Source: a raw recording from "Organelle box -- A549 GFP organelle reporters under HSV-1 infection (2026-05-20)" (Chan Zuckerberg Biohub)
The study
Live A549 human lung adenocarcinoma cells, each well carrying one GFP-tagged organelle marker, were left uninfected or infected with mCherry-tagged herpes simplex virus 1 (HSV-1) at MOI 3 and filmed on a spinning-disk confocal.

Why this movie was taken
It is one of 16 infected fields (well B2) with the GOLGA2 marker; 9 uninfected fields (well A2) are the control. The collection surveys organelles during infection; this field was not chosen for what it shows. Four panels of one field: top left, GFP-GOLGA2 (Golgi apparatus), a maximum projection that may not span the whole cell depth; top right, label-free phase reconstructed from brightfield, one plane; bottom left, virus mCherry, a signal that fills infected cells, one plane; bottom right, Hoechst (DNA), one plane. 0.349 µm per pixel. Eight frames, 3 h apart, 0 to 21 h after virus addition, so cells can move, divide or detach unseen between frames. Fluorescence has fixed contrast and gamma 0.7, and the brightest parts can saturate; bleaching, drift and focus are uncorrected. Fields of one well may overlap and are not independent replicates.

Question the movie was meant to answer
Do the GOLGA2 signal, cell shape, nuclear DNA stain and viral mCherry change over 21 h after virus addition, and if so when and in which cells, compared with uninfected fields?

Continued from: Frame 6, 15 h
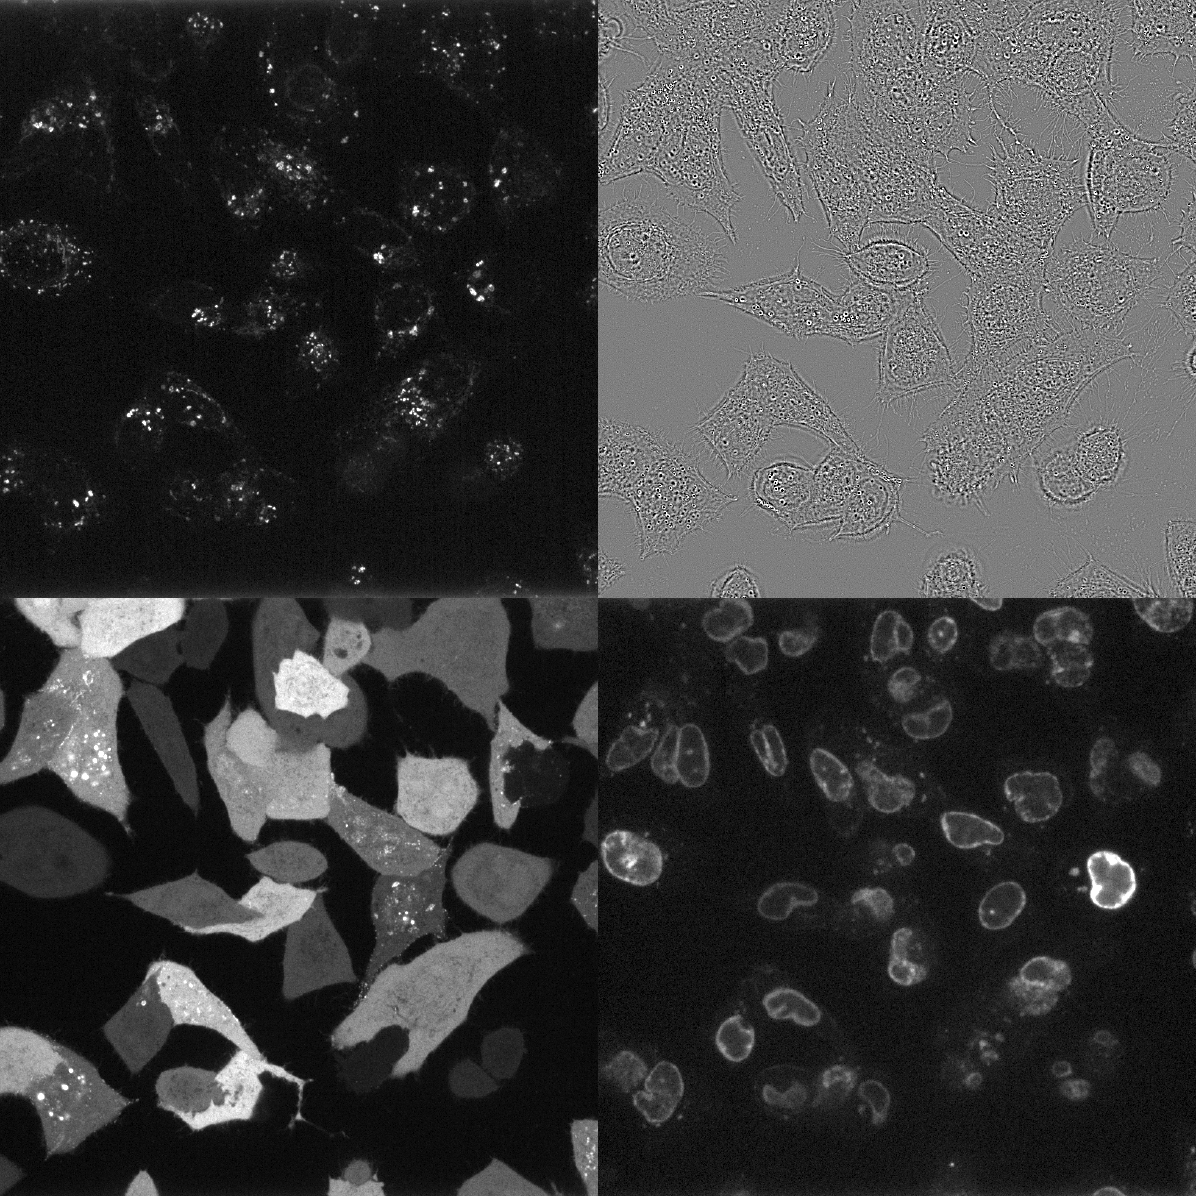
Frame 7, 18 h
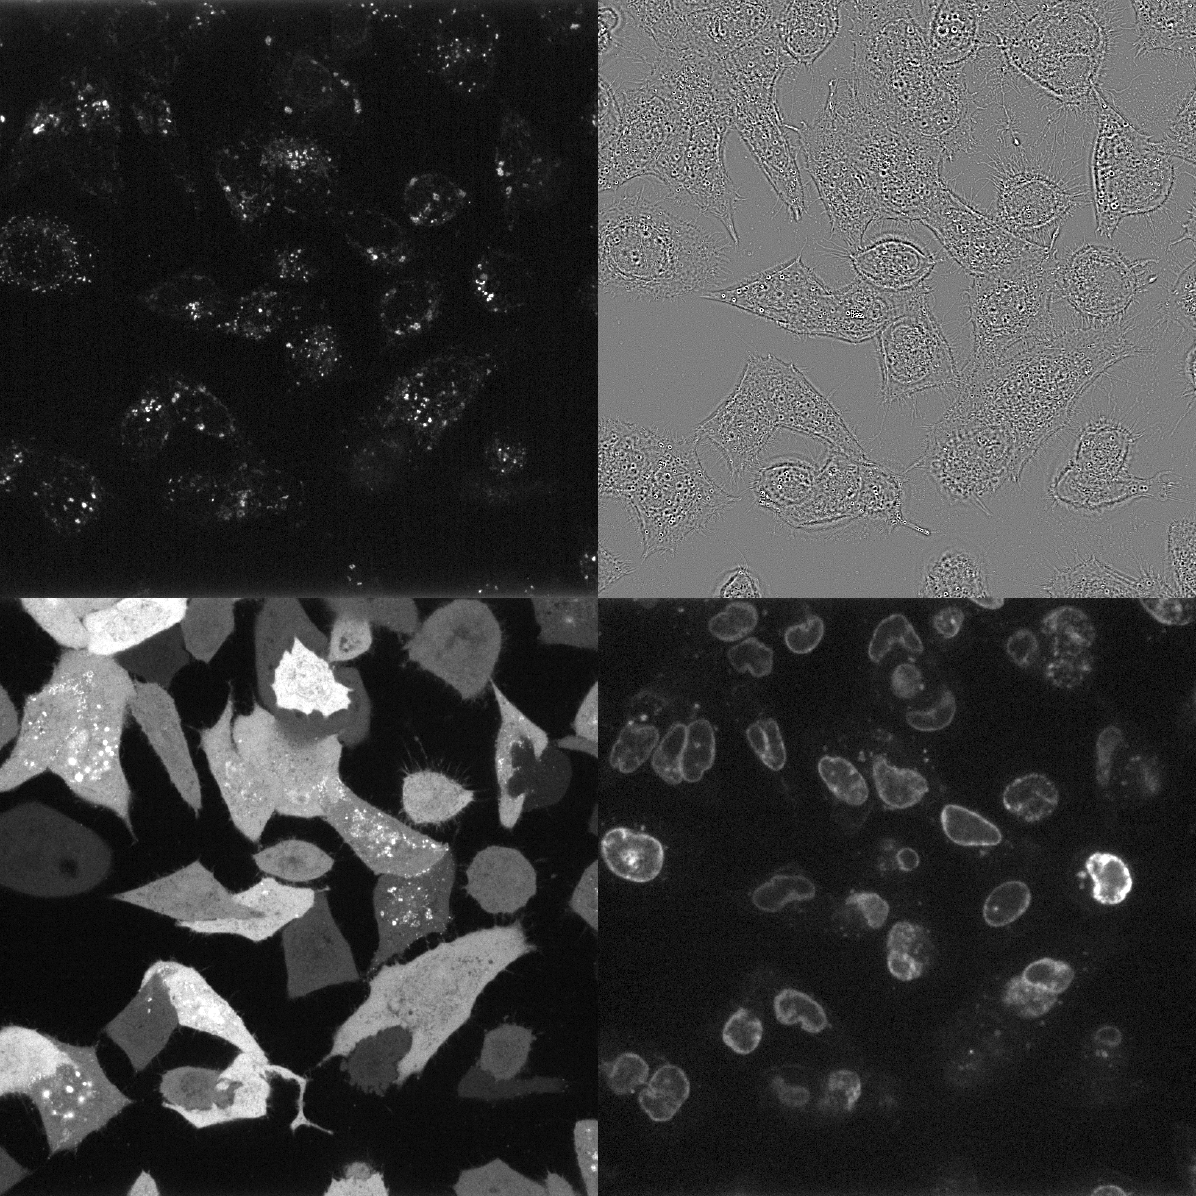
Individual infected cells are now contracting while the sheet as a whole holds its spread, with gaps no wider than at 15 h. A bright cell right of centre shrinks from a broad polygon of about 625 µm² to a small body of about 340 µm² trailing retraction fibres, and its GOLGA2 fragments crowd around the nucleus. The probably fused, three-nucleus cell near the top and the cell with the brightest nucleus also contract, consistent with weakened adhesion or altered cytoskeletal tension, although one of the lower-right pair respreads.

Chromatin changes with the contraction. Two nuclei of the three-nucleus cell, and the polygon cell's nucleus, now show Hoechst as scattered coarse specks rather than mainly a rim, perhaps marginal chromatin breaking up or a plane nearer the nuclear surface. The brightest nucleus is slightly smaller and lumpy again, so its shape may partly follow its cell's.

Late-onset cells keep accumulating viral protein: the spindle-shaped and notch cells brighten clearly. Puncta multiply in the upper-left group and the strap-shaped cell near the centre.

Some mCherry steps that I used against fusion have disappeared, in that upper-left group and among touching cells above centre. Local fusion could mix their cytoplasm, but converging expression or overlap remains possible; other steps persist.

GOLGA2 in the left-edge cell is finer and dimmer, while clusters survive elsewhere.

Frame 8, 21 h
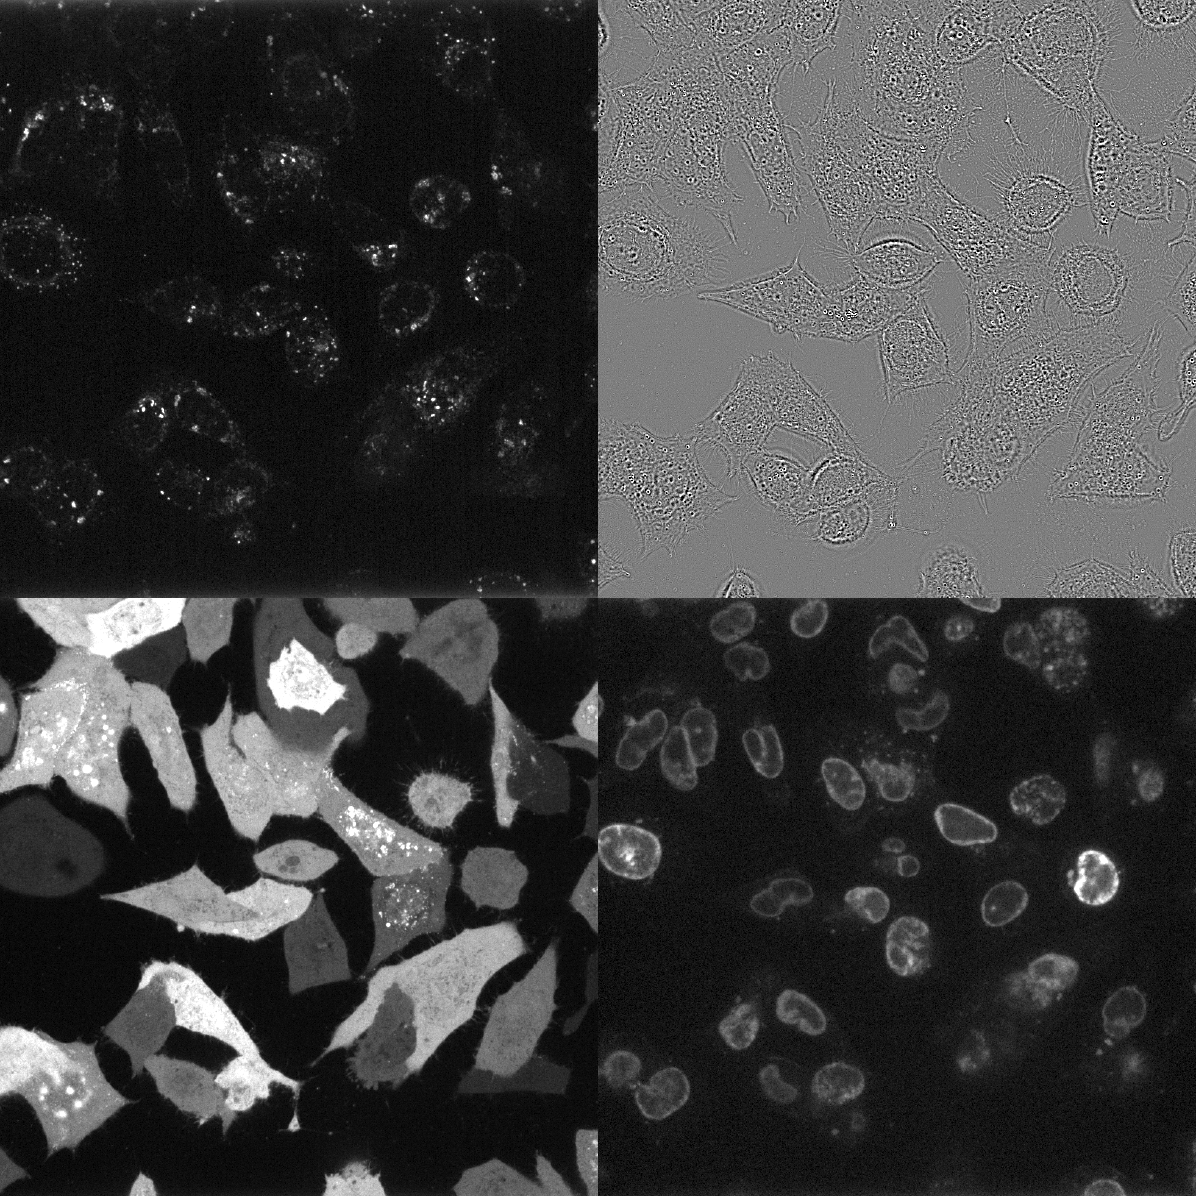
The infection ends this window with Golgi breakup still progressing in individual cells, and most cells remain attached. The rounded right-hand cell with the brightest nucleus has lost its one-sided GOLGA2 cluster, and fragments now encircle that nucleus, probably as stacks lose their linkage or microtubule anchoring. The left-edge cell keeps its fine GOLGA2 ring although its mCherry has stayed weak since early on, so dispersal does not track reporter level.

The spindle-shaped cell still accumulates viral protein, and puncta in the strap-shaped cell are larger and more clustered, perhaps by merging. In the upper-left group, a dotted mCherry border now separates equally bright cells, which weakens my suggestion of fusion there; sharp steps elsewhere also persist.

Rounding remains reversible: one lower-right cell has respread widely with scattered GOLGA2, while the branched process below retracts further. Hoechst-poor, rimmed nuclei persist. Uninfected fields must show how much of this is virus-specific.

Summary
HSV-1 reprogrammed this A549 sheet cell by cell, not in step. At 0 h most cells held GOLGA2 as a compact cluster beside the nucleus, the usual linked Golgi ribbon. Viral mCherry was barely detectable in two marginal cells at 3 h, filled many cells by 6 h, most by 9 h and nearly all by 15 h, at very different levels. Late onset could mean slow primary infection or spread from neighbours.

A few nuclei had Hoechst-poor hollows at 6 h and many by 9 h, with stain at the rim, as when replication compartments displace host chromatin (PMC6832731). Golgi clusters broke into puncta from 6 h, some encircling nuclei by 15 to 21 h, while others stayed loosely clustered. Fragmentation probably reflects lost stack linkage or microtubule anchoring; in HSV-1-infected fibroblasts it accompanies loss of the centrosome (PMC7948757). Cells retracted from 6 to 12 h. Later contraction affected individual cells, several respread, and most stayed attached at 21 h.

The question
All four readouts change, and differ from uninfected fields. Large GOLGA2 clumps fell from 31 to 2 over 21 h while separate spots rose from 84 to about 200 or more; in three uninfected fields clumps rose with cell number. Strongly rimmed nuclei went from none to roughly 40% of those measured, against 6% or less in controls. Gaps widened from about 12% to 25% of the field by 12 h, then eased to 20%; control sheets grew and closed their gaps, and their rounded cells included mitoses, which this field did not show. mCherry stayed dark in control cells.

The brightest GFP fell 61%, against 7 to 18% in controls, so most of that loss goes with dispersal. Nuclear Hoechst fell 68%, but 56% in controls, so most of its dimming is not viral. Two other infected fields changed alike in Golgi, but fields of one well are not independent replicates. Some mCherry-dark cells retract, so reporter signal does not predict shape, and 3 h gaps hide each cell's order of events.

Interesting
1. Golgi dispersal is uncoupled from reporter level. The left-edge cell fragments its GOLGA2 by 9 h, with mCherry below a tenth of the brightest cell then, and keeps a fine ring to 21 h. An early viral product or signalling may suffice. The observation is firm, the cause uncertain. Test by staining ICP4 and a late protein, blocking viral DNA synthesis with acyclovir, and imaging microtubules.

2. mCherry puncta, faint in one cell at 6 h, grow in a subset from 9 h while equally bright cells stay smooth. They could be viral assemblies, or lysosomes or autophagosomes holding mCherry, which resists acid. I am confident in the puncta, not their identity. Test with LAMP1, LC3 and capsid labels, and correlative electron microscopy.

3. Rounding is reversible. A lower-left cell respreads by 12 h and a lower-right one spreads widely by 21 h, while expressing mCherry. Adhesion may weaken and recover during infection. I am moderately sure, given possible identity errors over 3 h gaps. Test with minute-scale imaging of actin and paxillin, alongside UV-inactivated virus.

4. Local fusion is likely near the top, where neighbours become one mCherry territory with three nuclei and a shared GOLGA2 field between 6 and 9 h. Overlap is not excluded, and sharp mCherry steps elsewhere show it is not general. Test with a membrane label and mixed-colour cells.

